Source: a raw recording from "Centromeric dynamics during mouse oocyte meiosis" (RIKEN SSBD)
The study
A collection of confocal time-lapses of mouse oocytes in meiosis, made to follow SUMO, PIAS ligases, Sgo2 and PP2A at centromeres, and centromeric cohesion.

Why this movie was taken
It is one of several recordings of oocytes expressing PP2A-B56-mNeonGreen (green, the phosphatase fusion) with H2B-mCherry (magenta, chromosomes). No drug or other treatment is stated; strain and B56 isoform are not given. One panel, a maximum projection of 10 planes 2.7 µm apart, so depth is lost and overlapping objects merge. 0.068 µm per pixel; the field of about 30 µm is smaller than a whole oocyte. 234 frames, about 4.3 min apart, 0 to 1002 min; the stage at time 0 is not recorded. Eight frames are missing and black. Jumps of the whole field are probably microscope re-centring, and the target may leave the field. Smoothed, gamma 0.8, one fixed contrast per channel for this movie, so a weak channel may show mostly background; bleaching is uncorrected. The recording was not chosen for what it shows and may be uneventful.

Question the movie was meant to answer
Where is PP2A-B56 relative to the chromosomes during oocyte meiosis, and does its distribution or level change over time?

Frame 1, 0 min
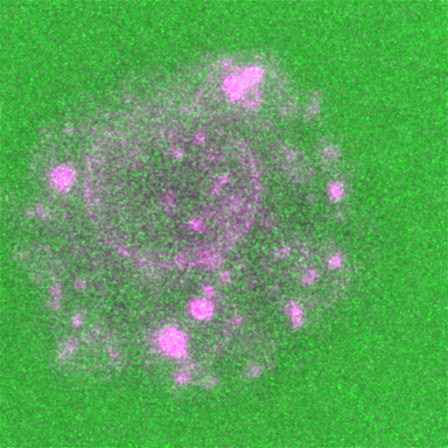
The oocyte is still in prophase I arrest, with its large nucleus, the germinal vesicle, intact. PP2A-B56-mNeonGreen fills the surrounding cytoplasm and is depleted from a rounded territory about 22 µm across, so the nuclear envelope is still keeping the two compartments distinct. Some of the signal over the nucleus may be cytoplasm above or below it, merged by the projection. I see no phosphatase foci on the chromatin.

H2B-mCherry marks decondensed chromatin with several compact clumps, probably clustered pericentromeric heterochromatin, many near the nuclear edge. A thin chromatin rim encircles a sphere of roughly 12 µm, most likely the nucleolus. This resembles the surrounded-nucleolus arrangement of well-grown oocytes, though the rim is faint and incomplete.

In other work, falling cAMP lets Cdk1 activate, the envelope breaks down and bivalents condense onto a spindle. Sgo2 then brings PP2A-B56 to centromeres, where it keeps the cohesin subunit Rec8 dephosphorylated and resistant to separase. Arm cohesion is cut at anaphase I while sister centromeres stay joined until meiosis II. B56 also binds BubR1 at kinetochores and helps stabilise microtubule attachments. The recording asks when, and how strongly, this cytoplasmic pool reaches the chromosomes.

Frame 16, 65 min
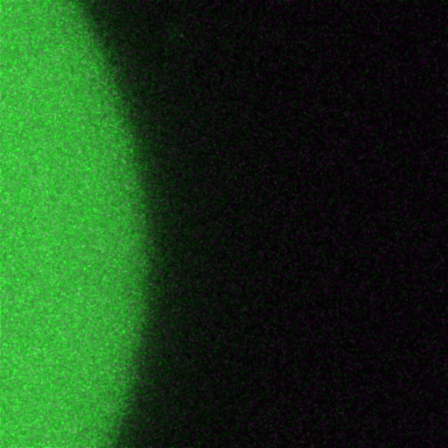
The oocyte was still in prophase arrest when its nucleus was last in view. The chromatin rim around the presumed nucleolus and the compact clumps persist at 9 to 17 min, and at 22 to 26 min the last visible edge of the germinal vesicle still carries dispersed clumps rather than condensing bivalents. PP2A-B56 over the nucleus wavers between about 73 and 88% of the cytoplasmic level up to 22 min, dipping and recovering, as expected when focus changes how much cytoplasm the projection includes. I would not call that envelope leakage. In companion oocytes of the same set, the phosphatase abruptly brightens within the nucleus at breakdown, 13 to 35 min into the recording; nothing like that is seen here by 26 min.

Between 22 and 26 min the nuclear edge and the fitted cell centre move by the same 5 to 5.5 µm, so the whole oocyte moved relative to the field and the nucleus did not migrate within it. The travel is fastest up to 30 min, then slower and with sideways swings. Whether the envelope has since broken down cannot be told.

What remains is peripheral cytoplasm, where PP2A-B56 is evenly spread without cortical enrichment. It fades at the margin, as expected where the curved cell thins. The dark exterior confirms that the cytoplasmic signal is a real, largely soluble-looking pool.

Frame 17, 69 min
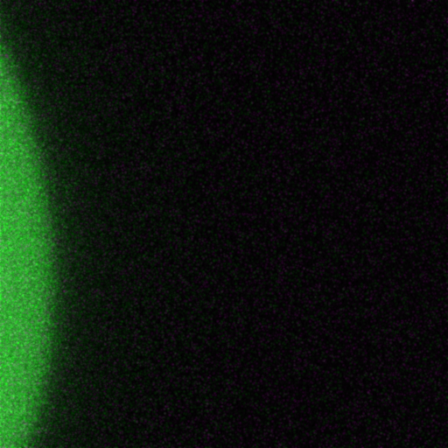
The oocyte shows no biological change that can be read here; more of it has simply left view. Its margin shifts about 6 µm in a single 4.3 min interval and keeps the same smooth, gentle curve. A whole cell moving relative to the field explains this better than cortical contraction, which would have to pull the surface in by micrometres without altering its curvature. Drift of the oocyte in its drop or a stage step would look the same.

The remaining sliver of peripheral cytoplasm still holds evenly spread PP2A-B56, with no cortical band or foci. It looks slightly dimmer, but only the thin edge of the cell is now sampled, so this is not evidence that the phosphatase is being lost. No H2B-mCherry-marked chromatin is in view, so whether the germinal vesicle is still intact, and whether any PP2A-B56 has reached the chromosomes, remains unknown.

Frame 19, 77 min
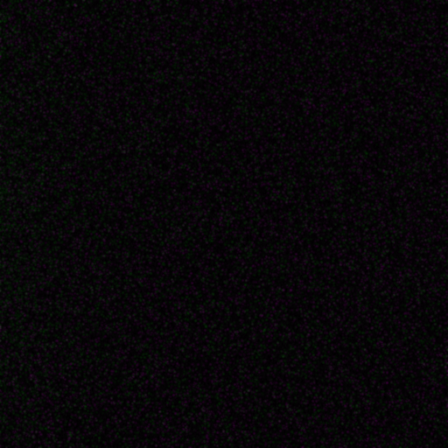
The oocyte has now left the field, so nothing can be read about its meiotic state at this moment. Its margin was only about 3.5 µm inside the field at 69 min, and a further shift at the pace already seen would carry it out by 77 min. What remains is detector noise, with perhaps a trace of PP2A-B56 haze on the side where the cell was last seen, which would fit an oocyte lying just beyond view.

The disappearance of PP2A-B56-mNeonGreen should not be taken as degradation of the phosphatase or lysis of the cell. Either could remove a soluble pool, but the earlier steady displacement of a smooth, intact margin makes movement relative to the field the simpler explanation. Whether the germinal vesicle has broken down, and whether PP2A-B56 has begun to reach the chromosomes, stays unknown until the H2B-mCherry-marked chromatin returns.

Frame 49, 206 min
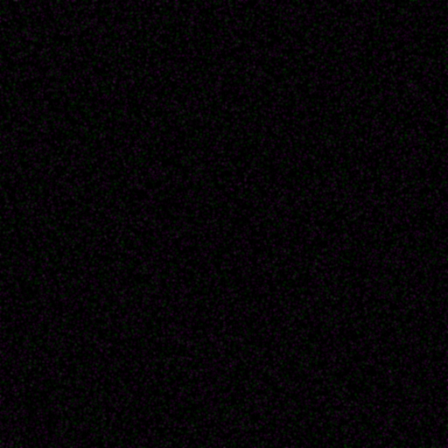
The oocyte stayed out of view from 77 to 206 min, so this stretch says nothing direct about its meiosis. The trace of PP2A-B56 haze on the side where it left has almost gone by 86 min, which fits a cell that kept moving a little further away. No H2B-mCherry-marked chromatin returns. Single-frame specks appear in the PP2A-B56 channel at 138, 159, 185 and 202 min and in the H2B-mCherry channel at 198 min. None recurs or has a partner in the other channel, so they are not centromeric foci.

The gap matters because of its timing. Companion oocytes of the same set break down the germinal vesicle 13 to 40 min into the recording and hold separated bivalents by about 110 min. If this oocyte was released with them, it has probably passed through that step unseen, and the first loading of PP2A-B56 onto chromosomes may have been missed. It was still intact at 26 min, so a delay or continued arrest also remains possible.

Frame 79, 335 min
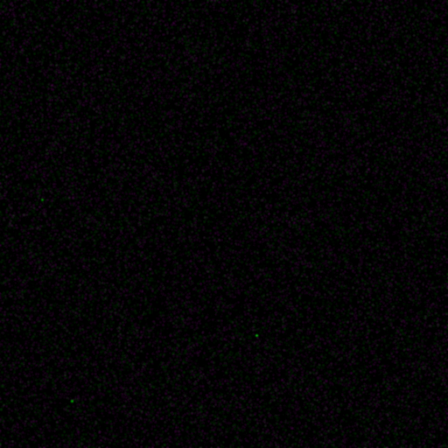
The oocyte is still out of view throughout 206 to 335 min, so neither its meiotic stage nor its PP2A-B56 distribution can be read. No cytoplasmic haze or H2B-mCherry-marked chromatin returns. The three PP2A-B56-channel points at 335 min are not centromeric foci: they are only about 0.2 µm across, near or below the resolution limit, scattered up to about 17 µm apart outside any visible cytoplasm, and present in that frame only. Isolated detector events are the likeliest source, though drifting debris is possible.

Companion oocytes of the same set are in prometaphase or metaphase I at this time, with paired PP2A-B56 foci at the centromeres of their bivalents. In other work Sgo2-recruited PP2A-B56 protects centromeric Rec8 there, and BubR1-bound B56 helps to stabilise kinetochore attachments. If this cell kept that schedule, the build-up before anaphase I is going unrecorded; whether it resumed meiosis at all remains unknown.

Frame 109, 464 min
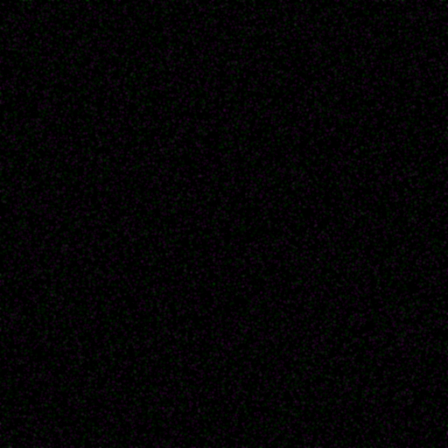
The oocyte remains out of view from 335 to 464 min, so its meiotic stage and PP2A-B56 distribution still cannot be read; neither cytoplasmic haze nor a chromosome-sized H2B-mCherry mass returns. A PP2A-B56-channel point at 400 min and an H2B-mCherry-channel point at 421 min each lack a partner in the other channel. At 353 min one point does appear in both channels at the same place, but it is well under a micrometre across and lasts a single frame. Such brief events in either or both channels fit isolated detector hits better than centromeric foci or chromosome fragments.

Companion oocytes of the same set enter anaphase I between about 370 and 435 min. By then PP2A-B56 has marked their bivalent centromeres, where in other work it shields Rec8 from separase; as homologues part, the fusion also gathers strongly at the spindle midzone between them. If this cell was released with them, its first division may have passed unseen in this interval. That is a schedule, not an observation; the cell may equally be arrested or delayed.

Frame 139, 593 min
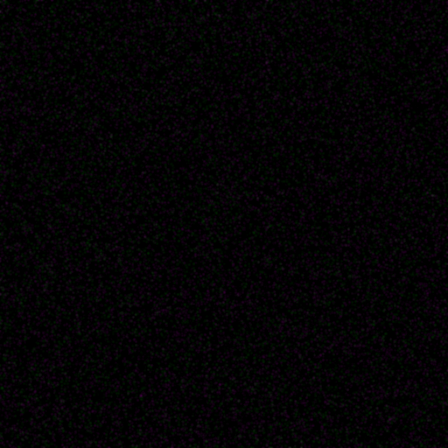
An oocyte probably came close to the field and moved away again, but its meiotic stage cannot be read. A very faint PP2A-B56 haze rises along one edge from about 503 to 516 min, wavers, steps up at 542 min, stays clear to 572 min while its peak shifts along that edge, and has nearly gone by 585 min. Its gradual fall-off and steady progression fit out-of-focus light from cytoplasm just outside view better than random noise. If it is the original cell, that cell still holds a diffuse phosphatase pool; a neighbouring oocyte is also possible. It approaches from a different side from the one where the original cell left.

No cell margin or H2B-mCherry-marked chromosome enters, and the lone points in either channel are again probably detector events. Companion oocytes of the same set have already finished anaphase I and are re-forming a plate for metaphase II. The displacement is not evidence that this cell did the same, so whether centromeric PP2A-B56 persists through arm-cohesin cleavage remains untested here.

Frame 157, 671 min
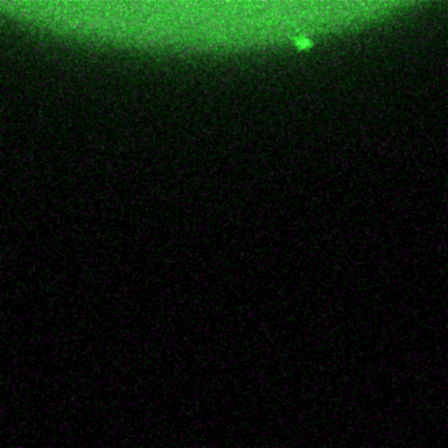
An oocyte has come back into view, still carrying abundant, evenly spread PP2A-B56 in its cytoplasm. It is not known whether this is the original cell. Faint haze comes and goes from 619 min, strengthens from 649 min, and gives way by 662 min to a curved margin just inside the field, about 3.5 µm in by 671 min. The margin's radius, about 34 µm where it can be fitted well, suits a whole oocyte and is far too large for a polar body, so a cell moving into view explains the change better than growth or cortical contraction. The graded halo beyond it supports the earlier reading of haze as light from a cell just outside view.

A PP2A-B56-channel focus about 1.3 µm across sits at the margin. It is larger than the earlier detector points, so probably a real object such as a surface vesicle, attached debris or an aggregate of the fusion. Its H2B-mCherry-channel signal is weak, no stronger than cytoplasm and possibly bleed-through, so it is not evidence of a centromere. No chromosomes are visible, so meiotic stage and centromeric loading remain unknown.

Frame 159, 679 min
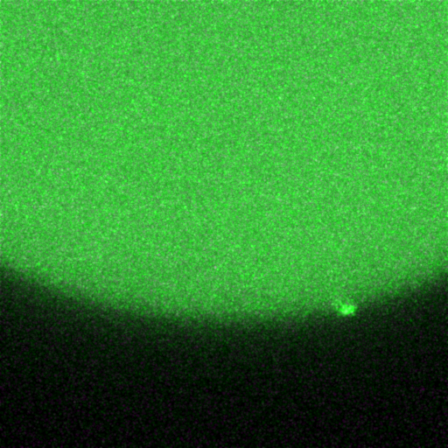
The oocyte is being carried bodily into view, still with a uniform PP2A-B56 pool in its cytoplasm. Its margin advances about 11 µm and then 8 µm in successive 4.3 min intervals, and the surface focus travels with it by the same amounts, first with a small sideways component. This shared displacement argues for movement of the whole cell or the stage over cortical spreading. The radius, now nearer 34 µm, still fits a whole oocyte.

The focus stays on the margin and looks irregular, a compact body with a fainter extension along the cell edge. That favours attached debris or a surface aggregate over a free particle.

About 20 µm of cytoplasm is now exposed, yet it contains no PP2A-B56-depleted nucleus, no spindle-like enrichment and no H2B-mCherry-marked chromosomes. A faint H2B-mCherry-channel mottle there could be unincorporated histone or bleed-through. Germinal vesicle breakdown cannot be inferred, because the nucleus or spindle may lie deeper in the cell.

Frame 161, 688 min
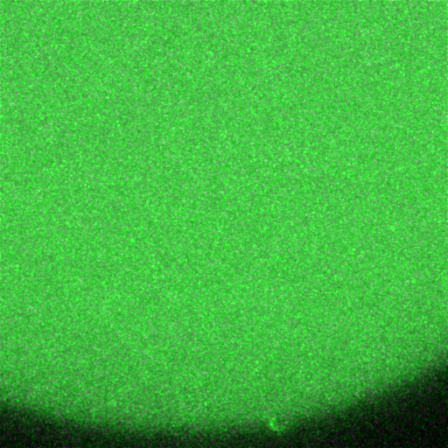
The oocyte is still being carried into view as a rigid whole, with its PP2A-B56 pool unchanged in pattern. Its margin and surface focus move together by about 4.5 µm in each of two successive intervals, slower than before and now with a clear sideways component. The lowest point of the curved margin shifts sideways by about as much as the focus, so this is translation of the whole cell or stage, with no sign of the focus gliding along the cortex.

At 684 min the focus is a bright, elongated body with the same faint extension as before; by 688 min it has dimmed to a short arc about 1.5 µm long. Its changing outline suits an irregular object drifting out of focus. One dim frame is not enough to call it a vesicle, so attached debris, a membrane remnant and an aggregate all remain possible.

About 29 µm of cytoplasm is now exposed without a depleted nucleus, chromosomes or a spindle-like enrichment. A central germinal vesicle of the original size would only just be reaching the edge of view, and could be missed at another depth, so meiotic stage remains undetermined.

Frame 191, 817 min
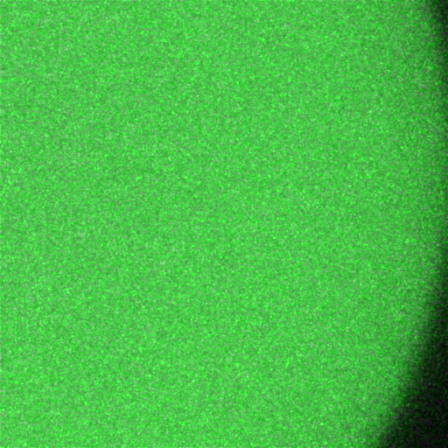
The oocyte has slowed and now shows its flank, still carrying a diffuse PP2A-B56 pool with no visible enrichment. The surface focus is last seen at 692 min, still on the margin as an irregular streak, which favours attached debris or a remnant over a round vesicle. The margin recedes by 710 min, then crosses the field obliquely at 731 and 753 min, and by 774 min the cell's side lies along the edge. Between 774 and 817 min the cell shifts back and forth by up to about 6 µm along its flank. This resembles passive movement of the whole cell or stage, though rotation could go unseen in featureless cytoplasm.

The curvature places the cell centre inside the field from about 705 to 722 min, when up to half of a central nucleus like the original 22 µm one would be exposed. No PP2A-B56-depleted zone or H2B-mCherry-marked chromatin appears there. That weakens the idea of a hidden central germinal vesicle, although an eccentric nucleus or one at another depth remains possible; a lone H2B-mCherry-channel point at 774 min is probably a detector event.

The diffuse H2B-mCherry-channel signal in the cytoplasm rises slightly while PP2A-B56 stays level, so bleed-through from the phosphatase does not explain it; continued synthesis of the histone could. The exposed margin shows no polar body, but most of the surface is unseen, so meiotic stage remains unknown.

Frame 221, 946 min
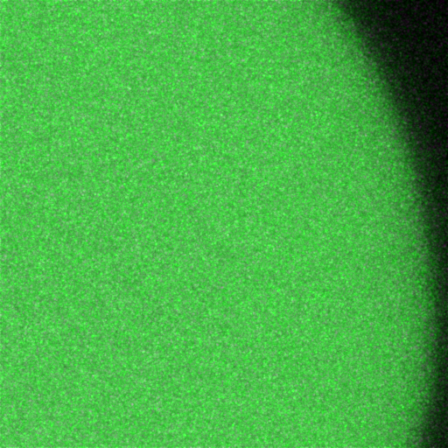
The oocyte keeps its diffuse PP2A-B56 pool for another two hours while it, or the stage, drifts in bouts. Its flank wavers by a few micrometres from 817 to 839 min, slides about 5 µm by 860 min and is nearly stable to 903 min. By 925 min the widest point of the margin has slid roughly 10 µm along the cell's side, and by 946 min it has come about halfway back. One circle of about 36 to 37 µm radius fits the margin throughout, so passive translation explains this better than cortical reshaping.

These shifts expose fresh stretches of margin without a polar body, cortical phosphatase band or H2B-mCherry-marked chromosomes. PP2A-B56 brightness shows no clear loss, although modest synthesis, turnover or bleaching could offset one another. The diffuse H2B-mCherry-channel signal creeps up a little further and then levels off. Companion oocytes of the same set are at metaphase II by now, with PP2A-B56 concentrated on their chromosomes, where in other work centromeric cohesion still joins sister chromatids. Here neither that stage nor continued prophase arrest can be established.

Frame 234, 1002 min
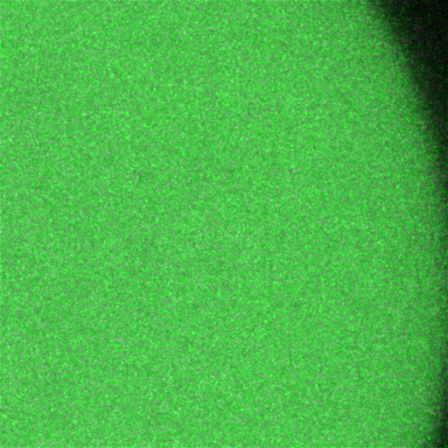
The oocyte ends the recording as it has been since its return, with a diffuse PP2A-B56 pool and no readable meiotic event. Its flank shifts by several micrometres and reverses repeatedly: the widest point slides about 6 µm along the side by 955 min, is back by 972 min, moves again by 985 min, swings the other way by 993 min and partly returns by 1002 min. The margin stays smooth with similar curvature, so this is whole-cell or stage movement rather than cortical contraction. Automated re-centring without chromosomes to lock onto could produce such wandering, but that is a guess.

No depleted nucleus, H2B-mCherry-marked chromosomes, spindle-like enrichment or polar body appears. The movie therefore shows PP2A-B56 depleted over the early prophase nucleus, only partly so in projection, and later diffuse in cytoplasm, possibly of another oocyte. It leaves untested whether the phosphatase loads onto centromeres or persists there after anaphase I; missing foci here are not evidence against either.

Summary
A prophase-arrested mouse oocyte keeps its chromatin inside a germinal vesicle. In other work, envelope breakdown gives cytoplasmic proteins access to the condensing bivalents, and Sgo2 recruits PP2A-B56 to centromeres to keep Rec8 resistant to separase (PMC12357305).

This movie shows only the starting state. At 0 min PP2A-B56-mNeonGreen fills the cytoplasm and is depleted over a nuclear territory about 22 to 24 µm across. H2B-mCherry marks decondensed chromatin, compact clumps and a rim around a presumed nucleolus. The nuclear edge is still visible at 26 min, moving together with the cell, and the whole cell is gone by 77 min. Apart from faint haze, clearest at 542 to 572 min and again from 649 min, nothing interpretable returns until a margin enters at 662 to 671 min.

An oocyte, perhaps not the same one, then re-enters with diffuse PP2A-B56 and a smooth margin. It shifts as a whole until 1002 min. No envelope breakdown, spindle, chromosome segregation or polar body is seen, so its meiotic progress is unknown.

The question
The movie answers the question only in part, for prophase I. At 0 to 26 min PP2A-B56 is mainly cytoplasmic, 73 to 88% as bright over most of the nucleus, and without visible foci on the H2B-mCherry-marked chromatin. The signal over the nucleus could be nuclear protein or cytoplasm merged by projection.

Whether the phosphatase reaches centromeres later, or stays through anaphase I, is not answered here, because no chromosomes are in view after 26 min. The frames from 671 to 1002 min show a persistent diffuse pool without clear loss, but cell identity and depth are uncertain. The empty frames reflect the cell's absence from the field, and the later lack of foci is not evidence against loading. Three companion recordings of the same set show what was missed: nuclear breakdown by about 40 min, PP2A-B56 foci on metaphase I bivalents, anaphase I at about 370 to 435 min with strong midzone signal, then PP2A-B56 on metaphase II chromosomes.

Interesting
1. The starting chromatin combines a faint, incomplete perinucleolar rim with many clumps spread through the nucleus (0 min). The oocyte may be between the non-surrounded and surrounded-nucleolus states; in other work an incomplete ring with diffuse chromatin marks this intermediate, in which transcription is being silenced (PMC9527251). Moderate confidence in the pattern, low in the staging. Hoechst staining with full z-stacks and an EU transcription assay would test it.

2. The diffuse H2B-mCherry-channel signal in the cytoplasm is about 20% higher at 688 min than at 0 to 65 min and about 35% higher by 1002 min, as displayed, while PP2A-B56 stays within a few per cent of its 26 to 47 min level. Bleed-through from a flat PP2A-B56 signal cannot explain the rise. Continued synthesis of the histone is a simple explanation; envelope breakdown releasing unincorporated histone, another cell or autofluorescence would also fit. Confident in the late rise, unsure of its cause. Whole-cell measurement through breakdown, with and without cycloheximide, would separate these.

3. A PP2A-B56-channel focus travels with the margin from 671 to 692 min, irregular and about 1.3 µm across, dimming to a short arc at 688 min and a streak at 692 min. It could be attached debris, a membrane remnant or an aggregate. A midbody remnant is a further guess, because companion oocytes concentrate the fusion at the midzone, though their structures are much larger and no polar body is visible beside it. Confident it moves with the cell, unsure what it is. A membrane dye and an mNeonGreen-only control would help.

